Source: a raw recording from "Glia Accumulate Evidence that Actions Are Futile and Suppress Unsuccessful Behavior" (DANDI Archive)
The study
The authors ask how the brain detects that actions are failing and switches between active and passive behaviour. Paralysed larval zebrafish swim fictively in virtual reality: tail electrodes record swim commands while a forward-drifting grating prompts swimming. In closed loop each swim moves the grating backward; in open loop this feedback is withheld.

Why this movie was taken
It is one of many light-sheet recordings of brain calcium during this task, here fish 20161109-2, 6 days old, open loop throughout. Top row neurons, bottom row radial astrocytes (glia); left fluorescence, right change from baseline (dF/F against each pixel's 20th percentile; white is +25% for neurons, +27% for glia). Brighter means more calcium. Cell types are inferred from labelling; the file names the channels the other way round, and the exact indicators are unsure. Seen from above, forebrain left, hindbrain right. Mean of 3 mid-depth planes, binned and smoothed; no motion or bleaching correction. 150 frames over 52.01 s, about 0.35 s apart; no scale. The grating drifts forward, at double speed at 3.4-3.7 and 38.3-38.6 s. Swim bouts were recorded at 0.6-23.2 s (23) and 35.7-51.3 s (16). The excerpt was placed around a randomly chosen swimming stop and may be uneventful.

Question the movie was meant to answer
Does calcium in neurons and in radial astrocytes change during swimming and pauses without feedback, and if so where and when?

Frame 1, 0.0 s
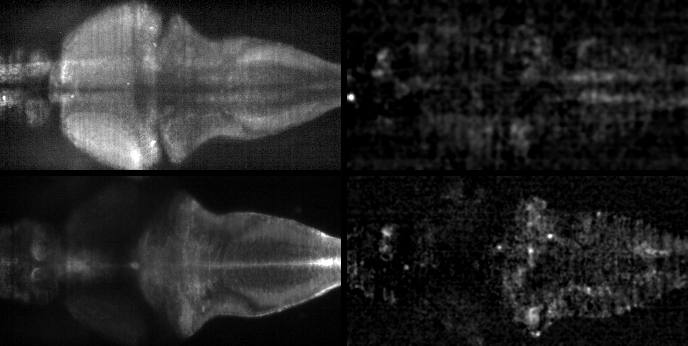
This is the brain of a 6-day-old zebrafish, with neurons and radial astrocytes reporting calcium separately. Neuronal label fills the forebrain, the broad midbrain lobes (mostly optic tectum), the cerebellum and the hindbrain. The glial label is strongest in the hindbrain, along the midline and outer rim with fine striations between, as expected of radial astrocytes with midline cell bodies and processes reaching the brain surface.

Forward visual drift normally drives swimming through midbrain and hindbrain circuits, and the resulting backward visual flow confirms that each swim worked. Here that confirmation is withheld. In other work on larval zebrafish, noradrenergic neurons signal such failures and raise calcium in radial astrocytes, which then help to suppress swimming. The recording asks whether either population's calcium follows swimming and pauses.

At this moment, just before the first recorded bout of the excerpt, activity is low. Hindbrain neurons show modest elevation in two paired stripes flanking the midline, probably premotor or locomotor-related columns still carrying calcium from earlier activity, though one frame cannot show this. Radial astrocytes are only slightly above baseline, in patches at the lateral front of the hindbrain and more diffusely behind, with no brain-wide glial surge.

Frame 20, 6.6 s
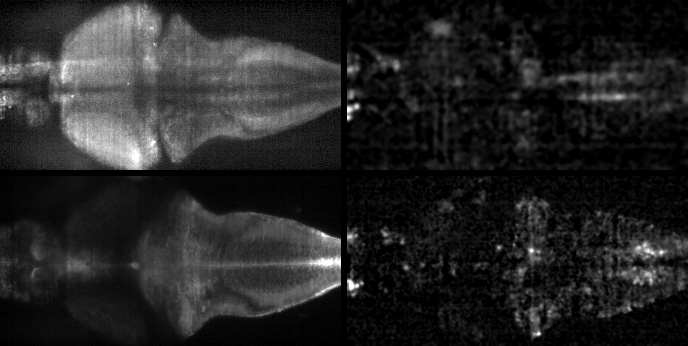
With swimming under way, neurons in the two columns flanking the hindbrain midline stay active and pulse roughly every 0.7-1 s, as expected of premotor or locomotor drive in successive bouts. One column also recruits a compact group at its front end, which climbs from 1.7 s to about +10% by 3.1 s, before the grating speeds up, while the other column's front stays quiet. Slow, one-sided activity here resembles the anterior hindbrain turning region, active on the side of a turn (PMC4841782), though its identity is a guess.

Lateral hindbrain neurons on both sides do the reverse, dipping as the columns brighten and rebounding about 0.35 s later. In other work, swim-suppressing lateral medulla neurons oscillate in phase with bouts (PMC12889612), so these could be related.

A tectal population on one side bursts by 4.2 s, just after the grating's brief speed-up, and has largely faded by 5.6 s. It may be visual or spontaneous; the fainter glial-channel patch fits crossover.

The glial channel mirrors both hindbrain patterns, in paired rear clusters and front flanks, but does not build up. Failed swims have so far produced no broad surge, and the fish keeps swimming.

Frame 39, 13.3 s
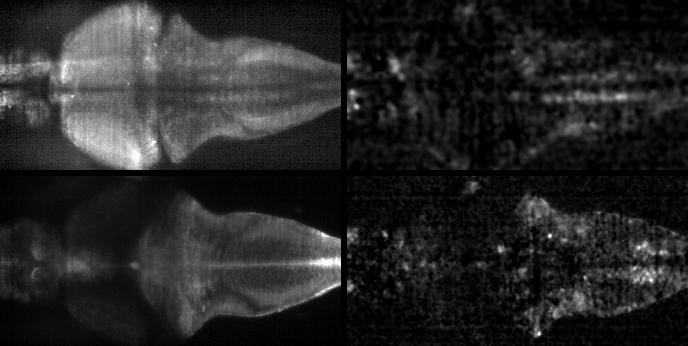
Swim drive continues without feedback, and the two neuronal columns beside the hindbrain midline stay active throughout, weakest around 9.4-10.5 s. From about 12 s the balance between the sides changes. The front group that led on one side has been fading for several seconds, and the opposite column now recruits its own front group, from near baseline at 11.2 s to about +8% by 12.9 s. Slow left-right alternation is characteristic of the anterior hindbrain turning region (PMC10171858), so the fish may be switching its turning bias, although the record here does not give swim direction. The one-sided tectal burst does not recur, leaving its cause open.

Lateral hindbrain neurons on both sides keep flickering in antiphase to the columns, mostly every 0.7 s or so, as swim-suppressing neurons released between bouts might.

The glial channel repeats both patterns: paired rear clusters brighten with the columns, and the front flanks with the lateral neurons. The repeated alternation at fixed sites points to bout-linked activity in labelled cells, though whether astrocytes themselves carry it is unclear. No progressive glial build-up is evident, so any accumulating failure signal remains undetected here.

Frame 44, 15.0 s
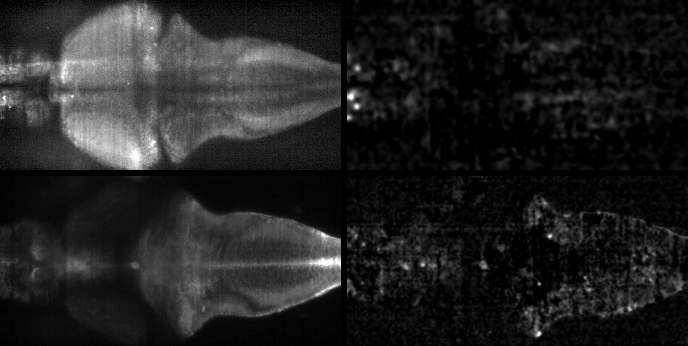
Drive in the paired hindbrain columns lapses after a pulse at 14.0 s. The neurons, one column still stronger, decline from 14.3 s and are low by 15.0 s. Recorded swimming continues until 23.2 s, so this is not the swimming stop. Probably premotor or locomotor calcium is clearing in a longer gap between bouts, although individual bout times within the run are not given. Some of the wider neuronal field dims with it, so a small change of focus may contribute.

Lateral hindbrain neurons answer the pulse in reverse: they are weak at 14.0 s, peak on both sides at 14.3 s, then subside by 15.0 s. A rebound just after a bout fits swim-suppressing lateral medulla neurons that help time bouts (PMC12889612), though these cells are not identified.

Radial astrocytes show no surge. Their rear clusters fade with the columns and their front flanks peak with the lateral neurons, so the glial channel again reports fast, motor-linked activity at these sites, whether in astrocytes or in other labelled cells.

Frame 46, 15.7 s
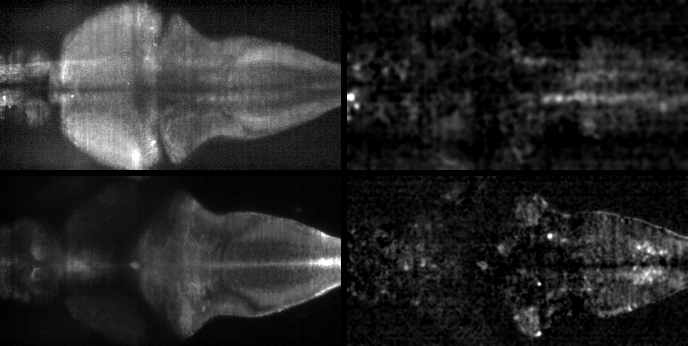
Hindbrain drive returns after a brief lull. Neurons in both midline-flanking columns are low through 15.4 s, then within one frame, by 15.7 s, one column lights up along most of its length, with weaker activity in its partner and surrounding hindbrain. The quick onset after a quiet gap fits a new bout recruiting premotor or locomotor neurons, probably including descending axons, though individual bout times are not given. It supports the earlier reading of a gap between bouts. The lateral hindbrain neurons are at a low point in this frame, keeping their opposite relation to the columns.

The rear hindbrain glial clusters reappear in the same frame, on both sides of the midline. That is fast for the slow, accumulating astrocyte calcium described in other work, so fast motor-linked input to astrocytes or label in some neurons is more likely. Simple crossover from the neuronal channel fits poorly, because these clusters are far stronger relative to the local neuronal signal than the tectal crossover patch was, as well as more symmetric and farther back. No broad glial surge follows.

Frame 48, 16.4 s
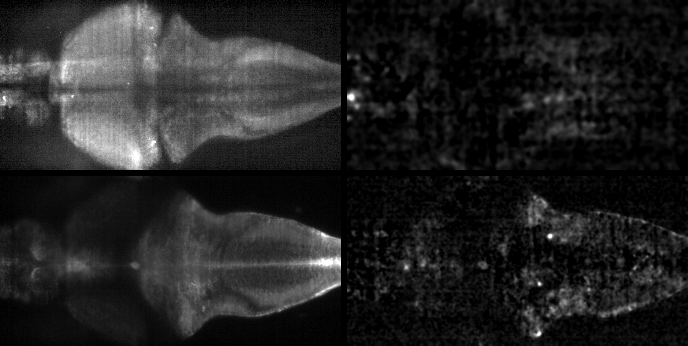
Hindbrain locomotor drive dies away quickly after the 15.7 s pulse. The stronger midline-flanking column is still active in its front half at 16.1 s, but by 16.4 s little more than spots at its front end remain, although recorded swimming continues to 23.2 s. A single bout followed by a gap would produce this, and a fall over about 0.7 s is plausible for a fast calcium indicator, though the exact indicator is unsure. The front spots belong to the group that became active on this side after 12 s and again outlast the rest, as slower or more persistent cells would.

Lateral hindbrain neurons rise on both sides at 16.1 s, as the columns fall, and remain raised at 16.4 s. They again follow a bout-like pulse after about one frame, which fits neurons that suppress motor output between bouts.

The glial channel swaps in the same way: the paired rear clusters fade while both front flanks brighten at 16.1 s, then partly weaken by 16.4 s. The exchange repeats at the same sites, so it is better explained by alternating activity than by tilt. No lasting glial build-up is visible.

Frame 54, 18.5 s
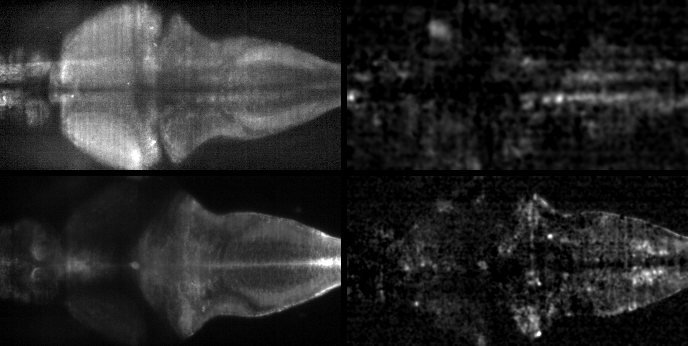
Hindbrain locomotor drive returns in pulses. One midline-flanking neuronal column lights up at 17.1 s, fades over about a second with its front half lasting longest, then reactivates along its length at 18.5 s, with its partner weaker. With the 15.7 s onset, that makes three pulses about 1.4 s apart, plausible for bouts that have become less frequent. The strongest bout of the record, at 18.1 s, is followed by the 18.5 s pulse, the largest of these three for the columns as a whole, which supports the bout reading; the fades then look like calcium clearance.

The paired rear hindbrain glial clusters pulse with the columns at 17.1 and 18.5 s. The front flanks and the lateral neurons beneath them do the opposite, raised at 16.8 s and low at both pulses. Such antiphase activity on both sides fits lateral neurons that restrain swimming between bouts, with cells labelled in the glial channel sharing the rhythm. It is too fast for the accumulating astrocyte signal described in other work, and no lasting glial build-up appears.

A small tectal patch brightens on one side at 18.5 s without a grating speed-up, so it may be spontaneous; its faint glial-channel match suggests crossover.

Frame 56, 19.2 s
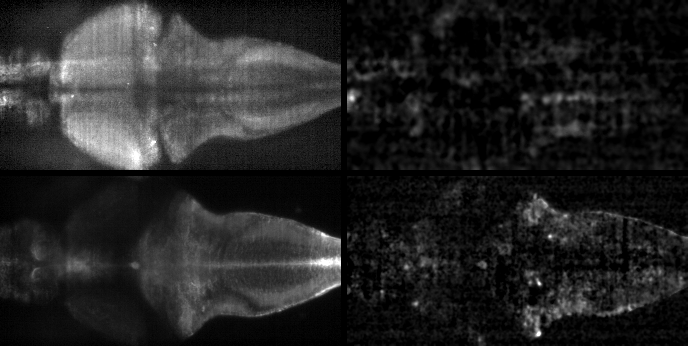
The latest pulse of hindbrain drive is winding down. The stronger midline-flanking neuronal column loses its rear half by 18.8 s, and by 19.2 s only a dim row of spots remains at its front, while its partner is close to baseline. This repeats the fade after 17.1 s and fits calcium clearing between bouts. The lingering front spots could be cell groups with longer firing or slower calcium clearance.

As the column fades, lateral hindbrain neurons become active at 18.8 s, more on one side, and persist at 19.2 s. They rise in the frame after the pulse, as after earlier ones, so they more likely fire between bouts than merely shift into view; swim-suppressing lateral medulla neurons would behave this way, but these cells are unidentified.

In the glial channel the paired rear clusters again weaken while both front flanks rise with the lateral neurons. The tectal patch decays over these 0.7 s, as a brief neuronal transient would. Glial calcium still shows no build-up.

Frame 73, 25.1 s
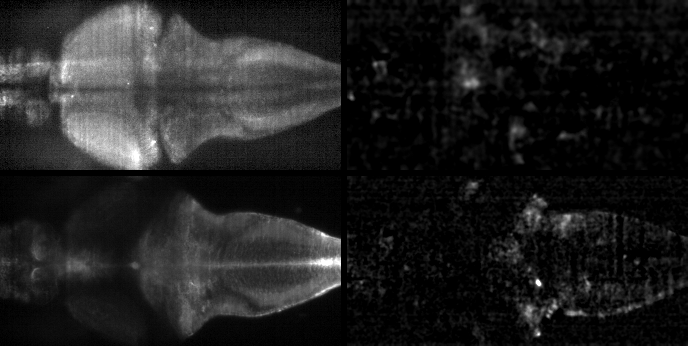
Swimming stops during this interval, and hindbrain locomotor drive winds down with it. The stronger midline-flanking column fires again at 20.2-20.6 s and decays to a faint line by 22.3 s. A last small, two-sided pulse at 23.4-23.7 s follows the final bout at 23.2 s, and both columns reach baseline by 25.1 s, which ties them closely to swimming.

Lateral hindbrain neurons dip at that last pulse, then brighten together on both sides by 24.4 s, about a second after the bout, and persist weakly. In other work, lateral medulla neurons are anticorrelated with swim vigour and suppress swimming (PMC12889612), so these may help hold the fish still, or simply be released when drive ends. A cerebellar patch on one side joins from 24.8 s.

A compact midbrain neuronal group near the midline, on one side, is active by 22.7 s, before the last bout, peaks at 23.7 s and is partly decayed by 25.1 s. It could be stop-related, visual or spontaneous; one coincidence cannot decide.

Glial front flanks peak with the lateral neurons at 24.4 s, at about +10%, but radial astrocytes show no broad surge around the stop, although one outside these planes would be missed.

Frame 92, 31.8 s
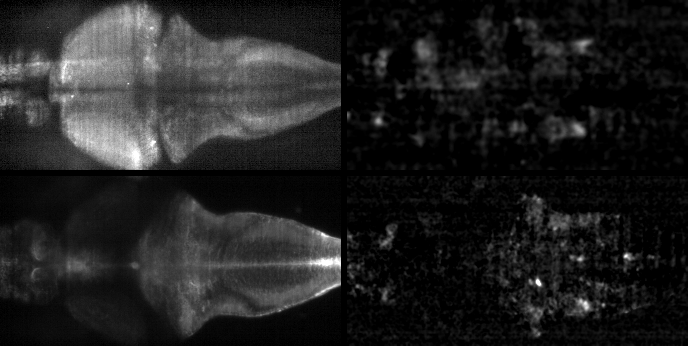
The fish stays passive, and the locomotor columns flanking the hindbrain midline remain at baseline throughout, which strengthens their link to swimming. Lateral hindbrain neurons meanwhile stay active on both sides. On one side, a thin streak present by 26.2-27.2 s becomes a broader patch by 29.7 s and persists to 31.8 s; the opposite side is patchier. The rapid flicker seen during swimming is replaced by slower activity. In other work, futility drives astrocytes to recruit inhibitory lateral medulla neurons, whose sustained activity accompanies motor suppression (PMC12265949). These cells could be related, but their identity is unknown. A cerebellar patch on one side is active too, strongest at 26-28 s.

The glial front flanks rise with the lateral neurons, peaking around 26 s, dipping at 28.3 s and recovering at 29.3-31.8 s. More broadly, glial signal over the cerebellum and lateral hindbrain has held level across swimming and the stop, and begins to sink from about 27 s. This could be astrocyte calcium subsiding, though focus drift is possible.

The midbrain group fades by 27.2 s but reactivates at about 30.7 s, weakening the stop-related reading. Forebrain-edge signal rises at 26.2-28.6 s in both channels, so movement or crossover may explain it.

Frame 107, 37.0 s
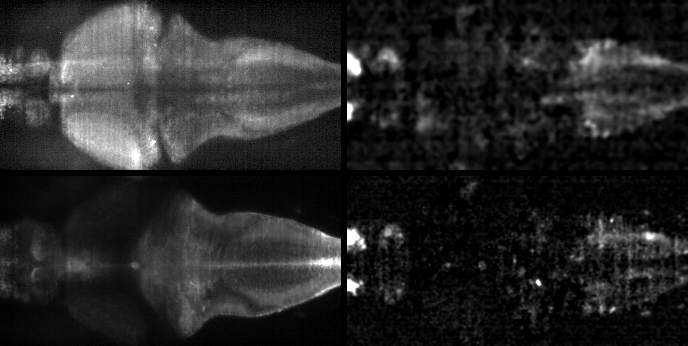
The fish ends its passive period and resumes swimming at 35.7 s. Before that, lateral hindbrain neurons flicker at 33.2-33.5 s, then fall close to baseline by 34.2 s, and the glial front flanks weaken with them. Release from a suppressive population would fit this order, but one trial cannot show causation.

Glial signal over the cerebellum and lateral hindbrain also sinks by about 3-4%, mostly between 31 and 34 s. In other work, astrocyte calcium raised by futile swimming stays elevated in the passive state and is back at baseline when fish re-engage (PMC12889612). This decline has the right timing, but it is small, and focus drift could mimic it.

The midline-flanking locomotor columns give a faint pulse at 36.0 s, the first frame after the first bout. The lateral neurons then flash on both sides at 36.7 s, and the columns return clearly at 37.0 s, when one also lights a medial streak at its front.

At 37.0 s, signal also rises across the rear hindbrain on both sides in both channels, probably swim-related recruitment. Paired forebrain-edge spots, intense in both channels since 36.3 s, suggest a slight shift there, so this is not clear evidence of an astrocyte surge.

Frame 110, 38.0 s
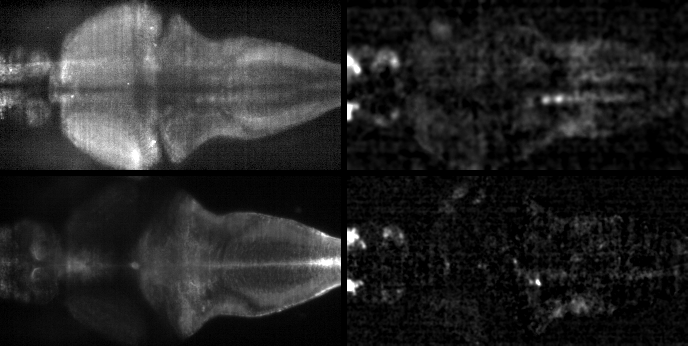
Locomotor drive now builds in the hindbrain. The medial streak of 37.0 s resolves into two compact neuronal groups at the front of the previously stronger column; they brighten to about +11% by 37.7 s and remain active at 38.0 s, with a weaker streak trailing backward and a fainter line on the partner side. This is the same side whose front group led before the stop, so the one-sided bias has survived, or been re-established after, a 12.5 s pause. The gradual rise fits calcium summing over the resumed bouts in slowly responding neurons, such as those of the anterior hindbrain turning region. It precedes the grating speed-up at 38.3 s, so that cannot be the trigger.

The broad rear hindbrain signal decays through 38.0 s, slowly in neurons and faster in the glial channel. A decaying burst of neuronal recruitment at swim onset would look like this, and the glial part is too brief for a lasting astrocyte response.

By 38.0 s lateral hindbrain neurons and the glial front flanks rise again, more on one side, consistent with a gap between bouts. There is still no broad glial surge.

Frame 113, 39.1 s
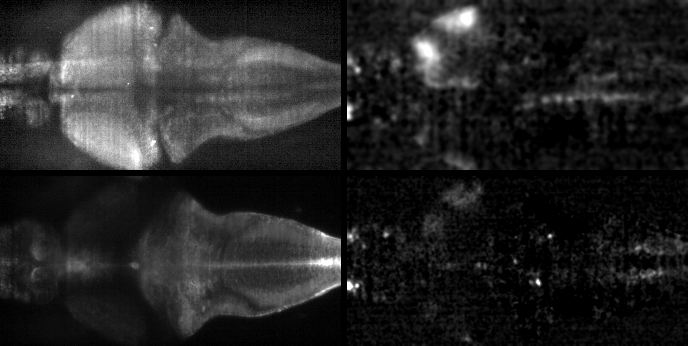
Midbrain visual circuits probably respond to the grating's second brief speed-up, at 38.3–38.6 s. One tectal lobe has a faint medial signal at 38.4 s, a distinct lateral patch by 38.7 s, and strong activity at its side and front, joined by a medial band, at 39.1 s. The opposite lobe shows only a weak lateral patch. The outer signal may be neuropil, where retinal axons contact tectal dendrites, and the medial band cell bodies. Two tectal bursts soon after two speed-ups favour a visual cause over the spontaneous one left open earlier, though the asymmetry is unexplained. Fainter matching patches in the glial channel fit crossover.

Hindbrain drive persists: the column's two front groups dim as activity evens out into a longer streak, so more locomotor neurons may be engaged. The front-flank glial patch is gone by 38.4 s, while weak paired rear clusters return by 39.1 s. With forebrain-edge signal also fading, the brain may be shifting back; no broad astrocyte surge appears.

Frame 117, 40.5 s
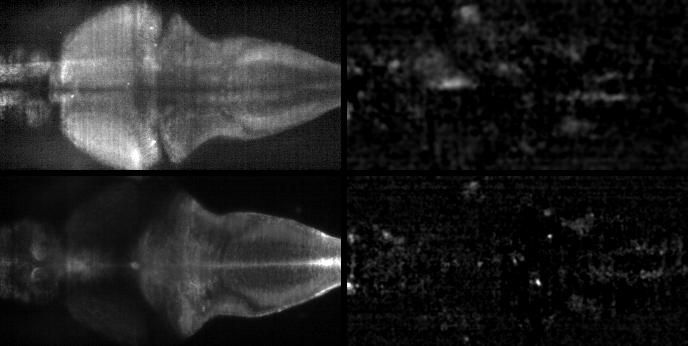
The tectal response to the speed-up is subsiding, but its parts do so at different rates. The front and lateral patches of the more active lobe fall steadily from 39.1 s and are faint by 40.5 s, while the medial band condenses into a compact, brighter segment by 39.8-40.1 s and outlasts them. If the outer signal is neuropil and the band cell bodies, as suggested earlier, this order could mean that retinal input ends first while somatic calcium clears more slowly, or that a subset of cells keeps firing. The opposite lobe's weak patch fades too. In the glial channel the lateral tectal patch shrinks to the same compact spot as the neuronal one, again fitting crossover.

Hindbrain locomotor drive continues weakly: the column dims at 39.8 s, recovers at 40.1 s and is shorter by 40.5 s. Paired rear glial clusters vanish and return with it, while lateral neurons and the glial front flanks appear at 39.4 and 40.5 s, out of step with it. This repeats the alternation seen in the first swim run and fits lateral neurons active between bouts. There is still no broad astrocyte surge.

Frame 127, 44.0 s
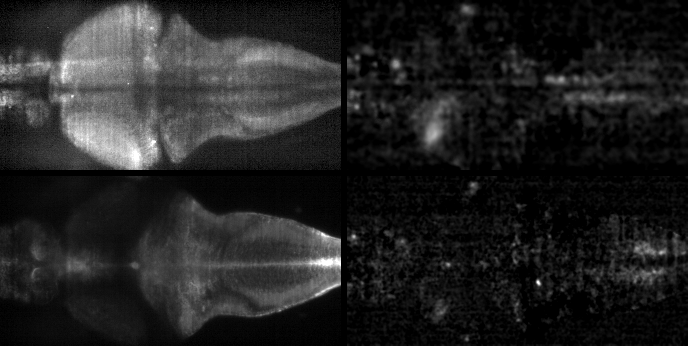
Hindbrain locomotor drive strengthens and its bias changes sides. From 41.2 to 43.3 s neurons in the usual midline-flanking column waver with small pulses, then by 44.0 s both columns are active, and the partner side starts farther forward, with compact front groups that jump from about +3% at 43.6 s to +7%. These are the groups that led early in the first swim run, while the opposite front groups are now weak. Left and right fronts have therefore taken turns again, as the turning region of the anterior hindbrain does in other work (PMC10171858), although swim direction is not given here.

The tectal response to the speed-up has ended: the medial band weakens from 41.2 s and is nearly gone by 42.6 s. At 43.6-44.0 s the opposite lobe produces a compact burst, absent at 43.3 s and over five seconds after the speed-up. This looks spontaneous, so the visual reading favoured at 39.1 s is now less secure. A faint glial-channel match again suggests crossover.

Paired rear glial clusters brighten with the columns at 44.0 s, as motor-linked signal at this site has throughout; there is still no broad astrocyte surge.

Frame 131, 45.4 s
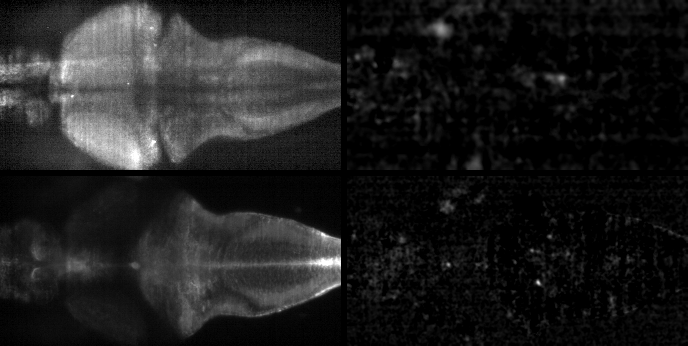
Hindbrain locomotor drive falls off soon after its two-sided pulse, although the swim run continues to 51.3 s, so this is probably calcium clearing in a gap between bouts. The usual column fades from 44.3 s and is close to baseline by 45.4 s. The partner column, which began farther forward, loses its rear part by 44.7 s, while its compact front groups stay active through 45.4 s. Such persistence at fixed sites suggests distinct cells with longer firing or slower calcium clearance, and fits a turning-related population better than neurons driving single bouts. Lateral hindbrain neurons and the glial front flanks rise briefly at 44.3 s, one frame after the pulse, as before.

The tectal burst decays smoothly to near baseline by 45.4 s, as a brief neuronal transient would. New patches form at the outer rear edge of that lobe, peaking near 45.0 s, and laterally in the opposite lobe by 45.4 s. With no speed-up, these look spontaneous. The second has a glial-channel match already clear at 44.7 s, while the neuronal signal was faint, so simple crossover fits less well here.

The paired rear glial clusters vanish by 44.7 s; no broad astrocyte surge follows.

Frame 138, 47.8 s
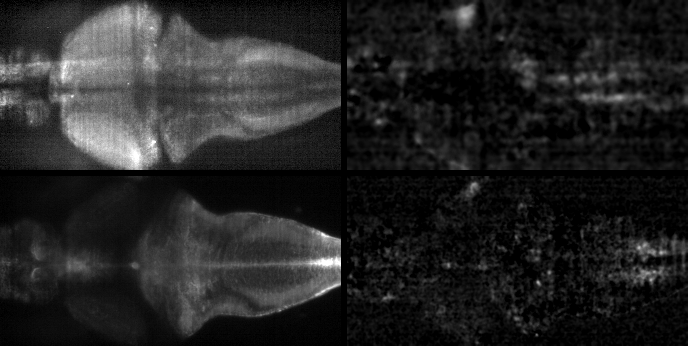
Hindbrain locomotor drive becomes rhythmic and two-sided. The midline-flanking neuronal columns brighten together at 45.7, 46.8 and 47.8 s and dim between, strongest in the usual column at 47.8 s. This roughly one-second spacing matches the average bout rate in this swim run, supporting bout-linked recruitment of premotor or locomotor neurons, though individual bout times are unknown. The partner column's front groups stay active through the dips, peak at about 46 s and weaken gradually to 47.5 s, as expected if they fire longer or clear calcium more slowly. A neuronal patch just ahead of them also persists and broadens.

Lateral hindbrain neurons light up between the pulses, at 46.4 and 47.1 s, and are weak at 45.7, 46.8 and 47.8 s, so the antiphase rhythm of the first swim run has returned.

The paired rear glial clusters return with each column pulse and the glial front flanks with the lateral neurons. Paralysis limits movement, and the rear signal is too strong beside the local neuronal change for simple crossover, so fast motor-linked calcium in cells labelled in this channel is likelier.

One tectal patch fades by 47.1 s and another appears farther back in the same lobe, probably spontaneous. Radial astrocytes still show no broad surge.

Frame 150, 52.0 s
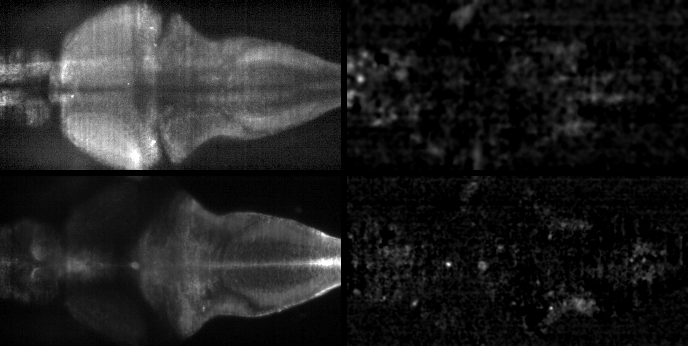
Hindbrain locomotor drive continues in pulses to the end of the swim run. The midline-flanking neuronal columns pulse again at 48.9 s, are low at 49.6-49.9 s, brighten at 50.3-50.6 s, dip at 51.0 s and rise once more at 51.3-51.7 s, as the last recorded bout occurs at 51.3 s. They weaken by 52.0 s. This fits calcium clearing after bouts, but the movie ends too soon to tell a true stop from another gap.

Lateral hindbrain neurons and the glial front flanks, mainly on one side, again fill the gaps: they rise at 49.2, 49.9 and 50.6 s, nearly vanish at 51.3 s and return at 51.7-52.0 s after the last bout. The paired rear glial clusters follow the columns instead. Forebrain spots persist from 49.2 s, partly matched in the glial channel and beside a dark patch, so a small local shift is possible.

Overall, column calcium pulses with swimming and lateral hindbrain calcium with the gaps between bouts and much of the pause. Radial astrocytes show no sustained, broad surge linked to failed swims or the earlier pause in these planes; their slow signal fell late in the pause and has stayed low.

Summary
In larval zebrafish, forward visual drift drives swimming through midbrain and hindbrain circuits. Withheld feedback makes each swim a failure; in other work noradrenergic neurons relay failure to radial astrocytes, which excite swim-suppressing lateral medulla neurons (PMC12265949).

Here, neuronal columns flanking the hindbrain midline, probably premotor or locomotor, pulsed with swimming. The last pulse (23.4-23.7 s) followed the final bout at 23.2 s, the columns stayed at baseline through the pause, and faint activity at 36.0 s followed the first new bout at 35.7 s. Compact groups at the columns' front ends took turns: one side led early, the other from about 12 s and after the restart, the first again from 44.0 s.

Lateral hindbrain neurons did the opposite, brightening between bouts, after the stop (24.4 s) and at 29.7-33.5 s, then falling by 34.2 s. Tectal neurons fired local bursts, two of them after grating speed-ups (4.2 and 39.1 s).

The glial channel showed fast signal at both sorts of hindbrain site, and a slow fall late in the pause, but no surge.

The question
For neurons, yes. The midline columns are bright in swimming (15.7, 44.0 s) and at baseline in the pause (25.1-31.8 s), with no pulses between 24.2 and 35.6 s. Lateral hindbrain neurons show the reverse, about 0.35 s after column pulses and for much of the pause (31.8 s).

For radial astrocytes the answer is partial. Rear clusters pulse with the columns and front flanks with the lateral neurons, too strongly for the crossover seen in the tectum, but astrocytes are not proven to be the source. Glial signal over the cerebellum and lateral hindbrain held level across swimming and the stop, fell about 3-6% between 27 and 34 s, before swimming resumed, and stayed low; focus drift could contribute. No surge precedes the 23.2 s stop, although one is obvious in another open-loop fish of this dataset, at about +75% in the hindbrain. One pause cannot exclude one elsewhere or in other trials.

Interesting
1. Lateral hindbrain neurons alternate with the columns within swim runs, rise just after the last bout and fall before swimming resumes. Swim-suppressing lateral medulla neurons behave similarly (PMC12889612), so they might time bouts and hold the pause, or simply be released when drive ends. The alternation is fairly secure; identity and cause are not. Bout-aligned averages over many pauses, then silencing these cells, would test this.

2. Front groups of the two columns lead in turn for many seconds, and the same side led before and after the pause. This resembles the anterior hindbrain turning region (PMC4841782), with moderate confidence. Left and right motor-nerve recordings would show whether fictive turns switch with them.

3. Fast glial-channel signal shares both motor rhythms (15.7, 16.1 s). Astrocytes might receive rapid input, or the line may label some neurons; leak from the glial into the neuronal channel is also possible. Single-colour fish with sparse glial label would separate these.

